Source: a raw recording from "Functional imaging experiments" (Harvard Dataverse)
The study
The authors image one mushroom body output neuron type (MBON03, MBON04 or MBON22) by two-photon microscopy in 27 head-fixed flies on an air-supported ball, each in five 5-min trials: alone, before, during, and 1 h and 2 h after a second fly enters. Flies are single- or group-housed (inferred from labels).

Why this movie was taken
It is trial 3 of 5 for one adult female, single-housed (inferred from "iso"), with the second fly just let into the arena; this fly's alone trial is the control. MBON04 (MBON-beta'2mp-bilateral) neurites express GCaMP6s and tdTomato. Three panels show one field: top, GCaMP6s (green, calcium); middle, GCaMP6s dF/F, black (0 or less) to pale yellow (3 or more), F0 being each pixel's 20th percentile; bottom, tdTomato (magenta, calcium-insensitive). Single plane, 300 frames 1.00 s apart, each a mean of 8 raw frames; 0.311 µm/pixel, orientation unknown. Rigidly aligned and smoothed, edges filled by reflection. No timed stimulus; walking and encounters are not shown. Drift, deformation and bleaching are uncorrected, so changes shared with tdTomato may not be calcium. The authors excluded the first minute because scanning onset appeared to affect fluorescence.

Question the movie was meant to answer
Does calcium in MBON04 neurites change over these five minutes, where and when, and is any change absent from tdTomato?

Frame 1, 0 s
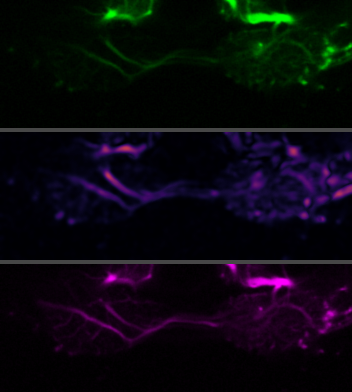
MBON04 carries the mushroom body's readout of odour and experience out to the rest of the brain. In other work, its sparse dendrites lie in the β'2m and β'2p compartments, where Kenyon cells provide cholinergic input and local dopamine neurons adjust synaptic strength, and its dense glutamatergic axons reach both hemispheres (PMC4273437); activating it together with related glutamatergic MBONs promotes avoidance, though its own share is unresolved (PMC4273436). Spikes and synaptic input should raise calcium and therefore GCaMP6s, whose slow decay blurs rapid firing, while tdTomato reports only how much neurite lies in the plane. The trial asks whether this output changes while a previously isolated female shares the arena with another fly.

Here the plane cuts a long process linking two arbors, one with two smooth branches, the other a dense mesh with swellings that are probably boutons. Thick, bright segments lie above both; which parts are dendrite or axon cannot be told here. GCaMP6s is already above its low-percentile baseline along the branches, in scattered swellings and in one upper segment, whereas most of the brightest segment is near baseline, so brightness is not activity. This may be moderate calcium, but tdTomato has no dF/F here, and starting position, bleaching or scanning onset could also contribute. No social response can be inferred yet.

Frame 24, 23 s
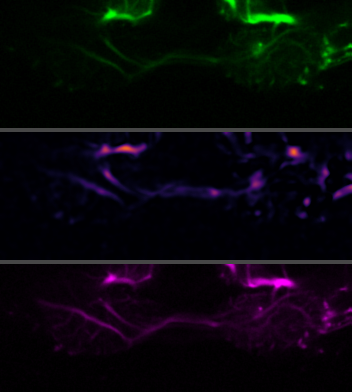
MBON04 calcium probably rises and falls in bouts here rather than holding steady. GCaMP6s jumps within the first second through the dense mesh and along the two smooth branches, peaks there at 1–2 s and in the curved process at about 5 s, and fades by 10–12 s. It rises again from 13 s, holds to about 20 s, then falls until most of the mesh is near baseline at 23 s. The linking process is brightest in this second bout, and the curved process swings most. Because both arbors rise and fall together, the likely source is shared drive, such as bursts of Kenyon cell input or spiking that spreads through the neurites, rather than isolated local synaptic events.

tdTomato shows no jump at the start and only a few per cent at the second rise, which favours calcium. However, it dims by about a quarter in the curved process between 5 and 23 s and the bright upper segment changes outline, so a plane shift deepens the last drop. A similar first-second jump opens this fly's other four trials, so the first peak probably belongs to scanning onset. The upper hot spots stay high throughout, suggesting either sustained local calcium or a positional offset from F0. No link to the second fly can be drawn.

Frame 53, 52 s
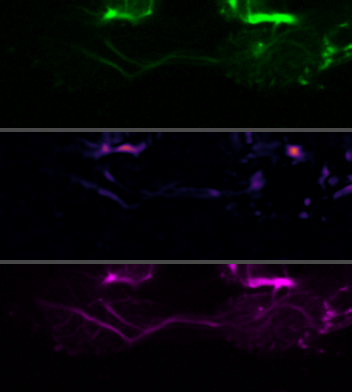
MBON04 produces another bout of calcium, then quietens further. GCaMP6s is low at 28–30 s, climbs by 33–34 s through the mesh, its swellings, the linking process and both smooth branches, stays raised to about 42 s, and has left most of the mesh at baseline by 47 s; the branches fade further by 52 s. About ten seconds is long for GCaMP6s decay alone, so the neuron probably received sustained or repeated drive, perhaps a run of Kenyon cell input, though sampling cannot separate individual bursts.

The bout opens with a small plane shift: between 30 and 34 s tdTomato gains about a fifth in the swelling beside the linking process and in the upper segments, so most of the swelling's and hot spots' brightening is positional. In the linking process and branches tdTomato stays level, in the curved process it falls, and in the fine mesh it gains under a tenth while GCaMP6s gains about a third, so calcium is the better explanation there. The bout remains inside the excluded first minute, and its cause, social or otherwise, is unknown.

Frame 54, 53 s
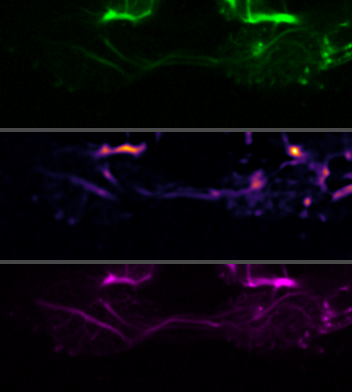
MBON04 probably begins another calcium rise within this single second, but the brain also shifts, so the two must be separated. GCaMP6s dF/F goes up in the linking process, across the dense mesh and in several swellings, and faint signal appears in fine neurites of the opposite arbor. A one-second onset is compatible with GCaMP6s responding to a burst of input or spiking, and the spread over both arbors again suggests shared drive.

tdTomato changes shape at the same moment: an oblique process in the mesh comes into view, the bright segment above it thins along part of its length, and the branch fork fades. The matching GCaMP6s changes at the oblique process and fork are therefore best read as a plane shift, perhaps from the fly moving, though behaviour is not shown. Fine mesh and linking process gain no comparable tdTomato, so calcium is more credible there. One frame cannot show whether it lasts, and it still falls in the excluded minute.

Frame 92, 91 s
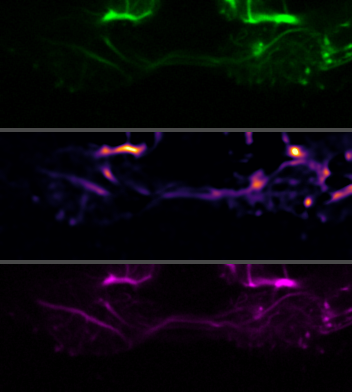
MBON04 keeps producing calcium bouts after the excluded first minute, so scanning onset alone is unlikely to explain them. The rise at 53 s is still present in the mesh and linking process at 59 s, making it more than a one-frame jump, and is largely gone by 66 s. GCaMP6s then climbs strongly at 71–72 s, holds in the branches to about 76 s, declines with a small rebound near 80 s to another trough at 85–86 s, and returns in two steps at 88 and 91 s along the branches, linking process and mesh. Relatively fast rises and slower falls fit bursts of drive followed by calcium clearance and GCaMP6s decay.

The onsets at 71 and 88 s come with abrupt tissue movement. At 71–72 s tdTomato gains about a third in the swelling beside the linking process and about a fifth in the upper segments and opposite arbor, and much of this new position persists, so dF/F there is inflated. In the smooth branches, however, tdTomato falls while GCaMP6s rises, and in the fine mesh GCaMP6s gains about three times as much as tdTomato, so calcium did rise. The branch fork fades mainly by leaving the plane, and the upper hot spots follow position. Walking, the second fly or spontaneous activity could each supply the shared drive.

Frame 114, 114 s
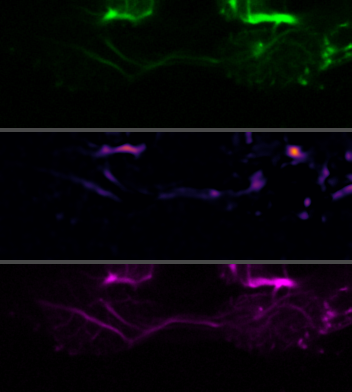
MBON04 holds its last bout to about 98 s, then comes down within roughly seven seconds as drive stops and calcium is cleared. GCaMP6s dips slightly at 95 s and recovers at 97 s in the mesh and its swellings, so renewed input probably prolonged the bout. From 98 s it falls together in the fine mesh, the curved process and both smooth branches, and all are close to their low level by 103–105 s with tdTomato changing little. This parallel fall across both arbors again suggests shared drive ending. The weak dF/F that lingers along the linking process, its adjoining swelling and the curved process then stays nearly flat, so it may be a positional offset rather than residual firing.

The sharper change at 113–114 s is mostly a plane shift that partly reverses the displacements at 53 and 71 s: in tdTomato the swelling and bright upper segment dim, a process descending from that segment appears, and an oblique process replaces part of the curved one. Loss of GCaMP6s there is therefore largely movement, while the mesh, already at its trough, barely changes. The upper hot spots held through the fade and dimmed at the shift, strengthening the case for a positional offset.

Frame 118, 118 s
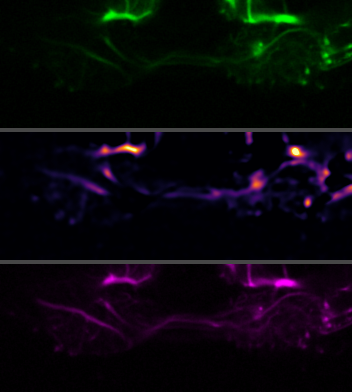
MBON04 starts another calcium bout, probably because renewed drive brings a burst of input or spiking. GCaMP6s stays low through 116 s, then jumps by 117 s in the linking process, the fine mesh, both smooth branches and faint neurites of the opposite arbor, and holds at 118 s. A rise within about a second across both arbors again favours shared drive over local synaptic events.

The brain shifts back in the same second: in tdTomato the process descending from the bright upper segment disappears, the curved process returns, and the swelling beside the linking process gains about a fifth, so dF/F gained in the swelling, the curved process and the upper hot spots is largely movement. In contrast, tdTomato in the linking process and branches stays level while GCaMP6s gains about 15 per cent, and the opposite arbor gains far more GCaMP6s than tdTomato, favouring calcium there. As at 53 s, the onset accompanies movement of the tissue, so a link to the fly's own behaviour is possible but untested here.

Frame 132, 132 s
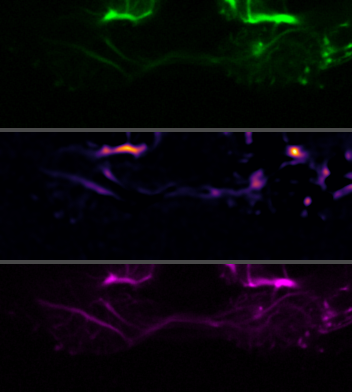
MBON04 sustains this bout for about twelve seconds, probably through repeated bursts of drive rather than one. GCaMP6s dips at 120–121 s, recovers by 123–124 s, and peaks again at 127–128 s, most clearly in the fine mesh. Neurites of the opposite arbor vary in step, again favouring shared input. In the mesh tdTomato changes only a few per cent while GCaMP6s rises by about a quarter between 121 and 128 s, so calcium is the better explanation there. The swelling beside the linking process is less certain, because its tdTomato also rises by about a seventh at 127 s and falls back by 129–130 s. The fall by 130 s in the mesh and opposite arbor fits drive ending, followed by calcium clearance and GCaMP6s decay.

At 132 s another partial plane shift begins: in tdTomato a process descends from the bright upper segment, the swelling dims and the branch fork starts to reappear. Loss along the curved process is therefore partly movement, but the linking process stays low in GCaMP6s while its tdTomato holds, so calcium is probably still low there. The recovery at 123 s came with no abrupt shift, so bouts and large tissue movements need not coincide.

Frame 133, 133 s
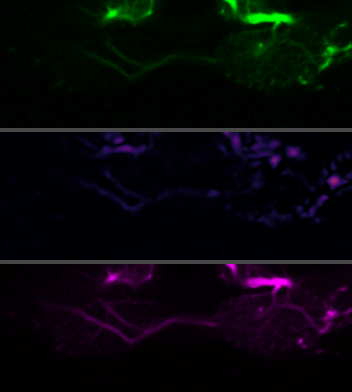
MBON04 probably stays in the trough after its last bout, and most of this one-second change comes from the brain moving rather than from neural activity. In tdTomato the plane shift begun at 132 s goes much further: the curved process disappears, an oblique process now runs to the bouton-like cluster at the mesh's far edge, and the branch fork fills in. The faint dF/F gained at the fork, cluster and lower mesh follows this newly sampled neurite, so it is poor evidence for new calcium.

The upper hot spots lose more than half their dF/F within this second, rather fast for GCaMP6s decay, while tdTomato in the segments beneath falls by a third to a half and changes shape, strengthening the case for a positional offset. The linking process keeps its tdTomato while its GCaMP6s slips slightly, which fits low calcium there. The tissue has come back to something like its position at the start of the recording, undoing the displacements at 53 and 71 s rather than repeating them; the fly's own muscles may be responsible, though behaviour is not shown.

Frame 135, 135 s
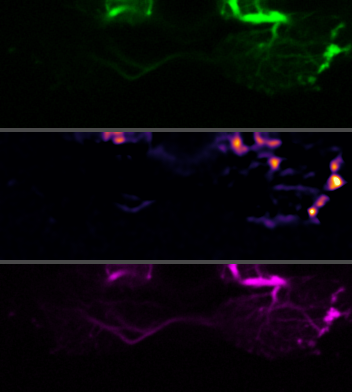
MBON04 shows no convincing new bout here; its brain tissue keeps moving, so the scan plane samples different neurites. The linking process loses its remaining dF/F by 134 s, but tdTomato dims there by nearly as much, and by 135 s both have dropped by about a third more, so this loss says little about calcium.

The large change comes at 135 s. dF/F flares in the bouton-like cluster at the mesh's far edge, in the upper segments and in the process descending from them, but tdTomato also strengthens in the cluster and descending process, and fine radiating neurites appear in the mesh in both channels. Meanwhile the smooth branches, their fork and the linking process fade in both. Earlier bouts raised both arbors together, so this opposite pattern points to displacement rather than shared drive. A low F0, set when the cluster lay mostly out of plane, would exaggerate its dF/F. Some local calcium there remains possible.

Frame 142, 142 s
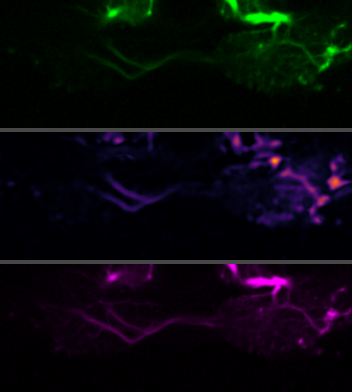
MBON04 stays quiet for about five seconds, then probably begins a new calcium bout as shared drive returns. From 135 to 140 s the tissue holds its displaced position: GCaMP6s stays low in the fine mesh and linking process, while dF/F in the bouton-like cluster stays high with only small fluctuations. A plateau that lasts as long as the displacement, while the other neurites are quiet, supports my reading that the cluster's flare was mainly positional.

The mesh starts to brighten at 141 s, and by 142 s dF/F has spread along the oblique process, through the mesh and into both smooth branches. The oblique process is the most telling: tdTomato already showed it in plane while its GCaMP6s was weak, so its rise is probably calcium entering with spikes or synaptic input. The branches gain some tdTomato as the plane partly shifts back, but their GCaMP6s gains more. The cluster dims in both channels, so its loss is largely movement.

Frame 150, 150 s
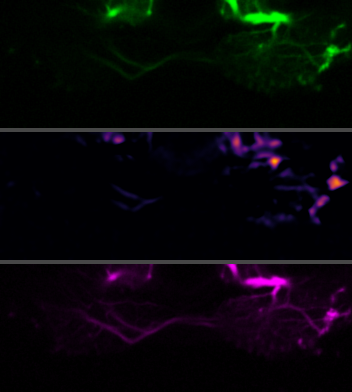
MBON04 ends this bout within a few seconds, probably because drive tapers off and calcium is pumped out of the neurites. GCaMP6s dF/F peaks at about 143 s, then falls steadily. The linking process is near baseline by about 146 s and most of the fine mesh by 149 s, while the oblique process and smooth branches keep only a faint signal at 150 s. tdTomato still shows the oblique process clearly at 150 s, within a few per cent of its earlier level, so its rise and fall now make a convincing calcium transient. The smooth decline fits clearance and GCaMP6s decay, perhaps with some residual firing. In both smooth branches and the linking process tdTomato also falls, by about a sixth to a fifth, and fine radiating neurites stand out more in the mesh, so renewed displacement accounts for part of the loss there.

The bouton-like cluster and upper hot spots stay high, even brightening slightly around 146–147 s, while the rest falls. Their plateau again looks largely positional, although local calcium cannot be excluded.

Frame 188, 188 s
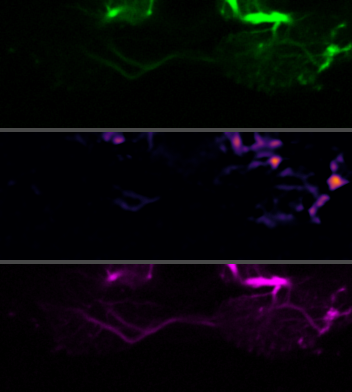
MBON04 keeps producing bouts, weaker in the mesh than the one at 143 s, probably because shared drive arrives in shorter or smaller bursts. After a low at 151–155 s, GCaMP6s rises at 156–163 s along the oblique process, in the fine mesh and in the smooth branches, falls to a trough at 166–168 s, and rises again at 171–173 s and 178–182 s. In the oblique process each rise lifts GCaMP6s by half or more above the troughs and reaches about four fifths of the 143 s peak, while tdTomato there stays within a few per cent, so these are credible calcium transients. From about 184 to 188 s the neurites are quiet.

The linking process shows little dF/F, but it also lies partly out of plane; relative to its tdTomato, its GCaMP6s rises with each bout, so activity probably still spreads between the arbors. At 152–154 s and again at 169 s tdTomato strengthens in the bouton-like cluster and dims in the branches, fitting brief further displacement that makes the cluster and upper hot spots flare. The tissue otherwise holds its displaced position, so their high plateau remains largely positional. Nothing here ties the smaller bouts to the second fly.

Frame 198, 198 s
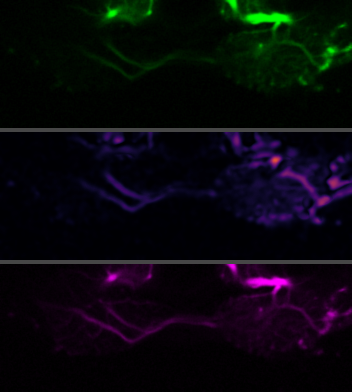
MBON04 stays quiet from about 184 to 196 s, then produces a stronger calcium bout, probably because shared drive returns. GCaMP6s in the mesh and smooth branches barely moves up to 196 s. By 198 s it has risen by about half along the oblique process and by about a quarter in the fine mesh, and it brightens in both branches and weakly in the linking process. A rise in both arbors within two seconds fits a burst of Kenyon cell input or spiking spreading through the neurites, so the neuron had gone quiet without losing its ability to respond.

The oblique process gains no tdTomato and the mesh only a few per cent, so calcium is the better explanation there. The branches and linking process do gain tdTomato, by more than a quarter, as the tissue shifts back toward them: the branches' GCaMP6s rises far more than that, but most of the linking process's gain is movement. The bouton-like cluster loses dF/F and tdTomato together, by about a quarter, with the same shift. Its brief high at 191 s, shared with the upper hot spots, was probably also displacement. Whether the second fly, walking or spontaneous input triggered the bout is unknown.

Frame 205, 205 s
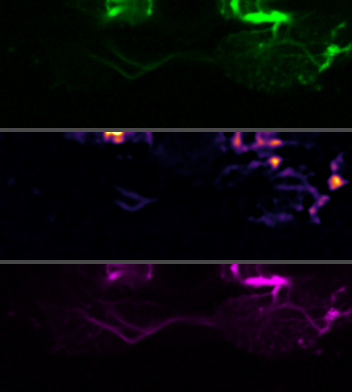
MBON04 holds this bout for about four seconds, probably through a second burst of drive, and then clears its calcium quickly. In the oblique process GCaMP6s is as high at 201–202 s as at 198 s, falls at 203–204 s and is clearly lower by 205 s, while its tdTomato changes little, so this is a convincing calcium plateau and decline. The fine mesh eases from 199 s and drops most between 204 and 205 s with steady tdTomato. The smooth branches recover at 201 s, in step with the oblique process, then fade until only a faint signal remains near their fork.

The linking process loses most of its dF/F by 199 s, but tdTomato falls by the same fraction in that second, so this is movement; relative to tdTomato its signal stays raised to about 204 s. Movement also adds to the final drop: by 205 s the far branches dim in tdTomato, fine radiating neurites emerge in the mesh, and the bright structure above the branches changes outline. The bouton-like cluster and upper hot spots brighten as the rest falls, again fitting displacement; the strongest flare touches the reflection-filled edge, making it especially weak evidence for calcium. Local calcium in the cluster remains possible.

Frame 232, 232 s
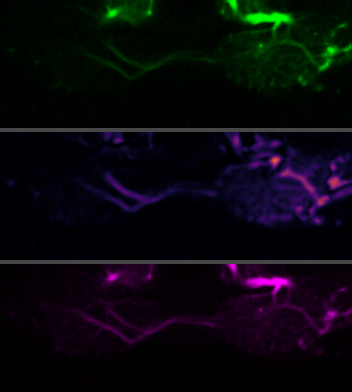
MBON04 gives a modest bout, falls quiet, and then probably receives a new burst of shared drive that raises calcium through both arbors. GCaMP6s rises at 208–211 s in the oblique process, mesh and smooth branches and more weakly at 216–220 s, with little tdTomato change in the oblique process and mesh, so these are probably small calcium transients. It reaches a trough at 226–228 s, begins to rise at 229–230 s and climbs steeply at 231–232 s along the oblique process, in both branches, and more weakly across the mesh and linking process. A rise over about two seconds of this breadth fits Kenyon cell input or spiking spreading through the neuron.

The tissue shifts partly back at the same time. Between 230 and 232 s tdTomato gains about a third in the linking process and branches while the bouton-like cluster loses about a quarter. In the oblique process, by contrast, tdTomato gains about 5 per cent and GCaMP6s more than half, and the branches' GCaMP6s also outruns their tdTomato, so calcium is well supported there; much of the linking process's gain is movement. The cluster and upper hot spots again oppose the other neurites, fitting displacement. The trigger remains unknown.

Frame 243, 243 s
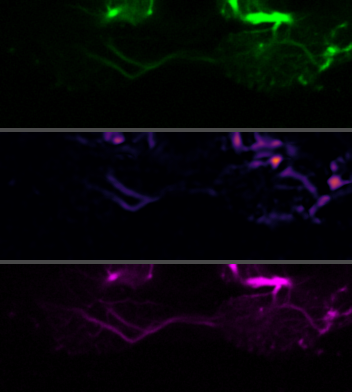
MBON04 sustains this bout for about ten seconds in three waves, probably because drive returns in bursts before calcium is cleared. After the peak at 232 s, GCaMP6s eases by 234 s in the oblique process, mesh and branches, rises again at 236–237 s, dips at 238–239 s, and at 240 s regains the 232 s level in the oblique process. From 241 s it falls steadily, and by 243 s most of the fine mesh and linking process are near baseline. tdTomato looks almost the same at 232 and 243 s, and in the oblique process it stays within a few per cent throughout, so both the waves and the final fall are convincing calcium changes. The smooth branches share them, which points to repeated shared input or spiking.

At 237 s the tissue also moves briefly: the bouton-like cluster and upper hot spots brighten while the linking process and branches lose tdTomato, and this has reversed by 239 s. The flare in the cluster and hot spots therefore fits displacement, but the mesh and oblique process stay high through it with steady tdTomato, so calcium was raised at the same time.

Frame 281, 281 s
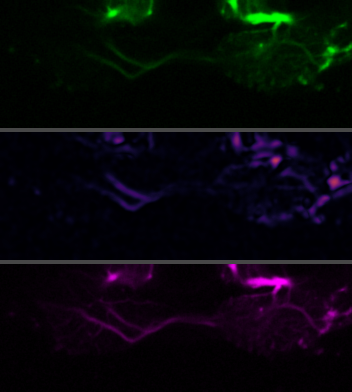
MBON04 produces two further calcium bouts, probably as shared drive returns in separate bursts. After a low at 244–249 s, GCaMP6s rises from 250 s and stays high at 251–255 s in the oblique process, across the mesh, along the linking process and in both smooth branches, with faint signal in the opposite arbor's fine neurites; the upper branch reaches its highest dF/F since the first 20 s. The bout fades by 258–260 s to a trough at 261–265 s. A small rise at 268 s leads to a second, weaker bout at 271–274 s that again includes the linking process and has faded by 277 s; activity stays low to 281 s.

This is some of the best evidence for calcium so far: from 247 to 253 s GCaMP6s rises by about two thirds in the oblique process and a quarter in the mesh, while tdTomato there changes by only about 2 per cent, and the fall is just as well separated. The breadth, with every neurite rising together, fits Kenyon cell bursts or spikes spreading through the neuron. The bouton-like cluster does not rise with either peak, and its brief flare at 246 s comes with a matching tdTomato shift, again supporting a mainly positional plateau. No cause can be assigned.

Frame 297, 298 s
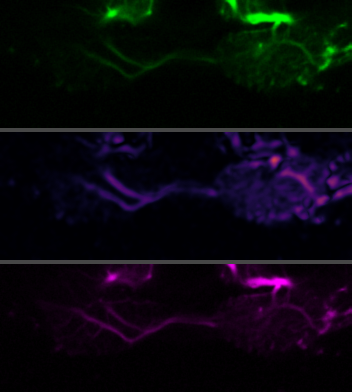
MBON04 fires two more bouts in quick succession, probably as shared drive returns in bursts of growing strength. GCaMP6s rises from 286 s and peaks at 287–289 s in the oblique process, mesh, linking process and branches, and has largely left the mesh by 290 s. It returns at 292–293 s across the mesh and linking process and stays raised there to 296 s while the branches keep falling, so the two arbors do not match exactly; local input, different clearance or slight drift could explain this. It then climbs sharply at 298 s in both arbors, with faint signal in fine neurites of the opposite arbor, and the mesh reaches its highest dF/F since the tissue was displaced at 133–135 s.

In the mesh and oblique process tdTomato changes by at most a few per cent across this last rise, so calcium is the better explanation there. In the linking process and branches tdTomato gains about a tenth to a sixth from 296 to 298 s, but GCaMP6s gains at least twice as much. The bouton-like cluster and upper hot spots instead flare at 285 s, before the mesh rises, and are lower at 298 s, again fitting slight displacement. Similar bouts occurred earlier, so nothing in this one points to the second fly.

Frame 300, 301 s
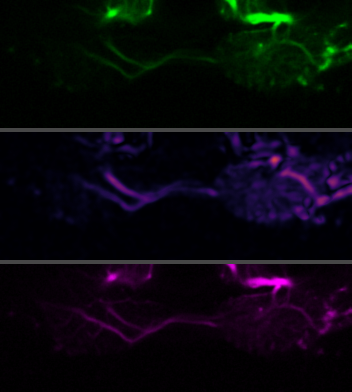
MBON04 ends the recording near the height of its last bout, probably because drive continues. GCaMP6s dF/F slips slightly between 298 and 300 s in the fine mesh and linking process, and the faint neurites of the opposite arbor weaken, but at 301 s the mesh, linking process, oblique process and smooth branches have all regained about their 298 s level. That recovery could be renewed input, though it is close to frame-to-frame flicker. tdTomato keeps nearly the same outline, and the bouton-like cluster and upper hot spots barely change, so movement contributes little here.

Across the five minutes, the best-supported calcium changes are repeated bouts shared by the mesh, oblique process and smooth branches, and by the linking process once its movement is allowed for. Cluster and hot-spot plateaus remain mainly positional. Bouts were smaller in the mesh between about 156 and 182 s, but strong ones followed, so the movie shows no lasting shift that could be assigned to the second fly. Similar bouts also occur in this fly's alone trial, so company is not needed to produce them.

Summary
MBON04 carries mushroom body output. In other work, Kenyon cells excite its sparse dendrites, dopamine adjusts those synapses, and its dense glutamatergic axons reach both hemispheres (PMC4273437). In this movie its neurites produced repeated calcium bouts, lasting a few to about twelve seconds and spanning the mesh and smooth branches together. GCaMP6s was raised around 1–5 (probably scanning onset), 13–20, 33–42, 53–59, 71–76, 88–98, 117–129, 142–147, 156–163, 171–173, 178–182, 197–204, 208–211, 231–242, 250–257, 271–274, 287–289 and 292–301 s, and fell to troughs between. Shared drive is the likely source: Kenyon cell bursts, or spikes spreading through the neurites. Whether the two arbors belong to one cell or to a left–right pair cannot be told here. Mesh bouts were smaller at about 156–182 s, but strong ones followed, including one at 250–255 s as large as that at 232 s. The tissue also moved: abruptly at 33, 53, 71, 88, 113–117 and, most of all, 132–135 s, after which it stayed displaced until a partial return began at about 231 s. The bouton-like cluster and upper hot spots mainly followed this movement.

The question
Largely answered. Calcium very probably changes in bouts, in the mesh, its curved or oblique process and the smooth branches. The cleanest evidence is in the oblique process and mesh: from 247 to 253 s GCaMP6s rose by about two thirds and a quarter, while tdTomato changed by about 2 per cent; at 142 and 232 s the oblique process gained about 60 per cent against 5–7 per cent in tdTomato. In the linking process and branches tdTomato itself rose by about a quarter to two fifths at 142, 198 and 232 s, so dF/F there overstates the bouts, but GCaMP6s relative to tdTomato still rose. Changes in the cluster, the swelling beside the linking process and the upper hot spots, and the jumps at 114 and 133–135 s, are largely positional. Slow trends stay uncertain because plane and bleaching are uncorrected. Bouts before 60 s fall in the excluded minute. The second fly is not needed for the bouts: after the first minute, the neurites of this fly gave 11 peaks alone, 11 with the second fly out of sight and 12 here, with similar swings in GCaMP6s relative to tdTomato (about 38, 39 and 33 per cent). Any subtler social effect needs encounters and more flies.

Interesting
1. Several sharp onsets (33, 53, 71, 88 and 117 s) came with abrupt tissue movement, and at 142, 198 and 232 s the plane shifted as bouts began, whereas 123 and 298 s had no abrupt shift. Brain-wide activity accompanies walking in other flies (PMC10168698), so MBON04 may receive movement-related or arousal drive, or movement may exaggerate dF/F. Low to moderate confidence; align volumetric, ratio-corrected signals with ball rotation, and image a GFP control.

2. Relative to tdTomato, the linking process followed the mesh after the first minute (correlation about 0.7–0.8), even when its dF/F looked near baseline, and the branches did too. This fits activity invading the whole neuron. Yet at 293–296 s the mesh stayed raised while the branches fell, so the arbors may sometimes be driven separately. Moderate confidence in the coupling, low in the divergence, because out-of-plane light is shared; combine voltage imaging of both arbors with single-cell labelling.

3. Lulls may be shorter in company. The longest quiet stretch after the first minute was about 35 s alone, 53 s with the second fly out of sight, 24 s here and about 20 s at 1 and 2 h. One fly, changing planes and bleaching make this low confidence, and it could reflect time on the ball; test more flies with a no-partner time control and encounters scored on video, and silence Kenyon cells or dopamine neurons to find the drive.

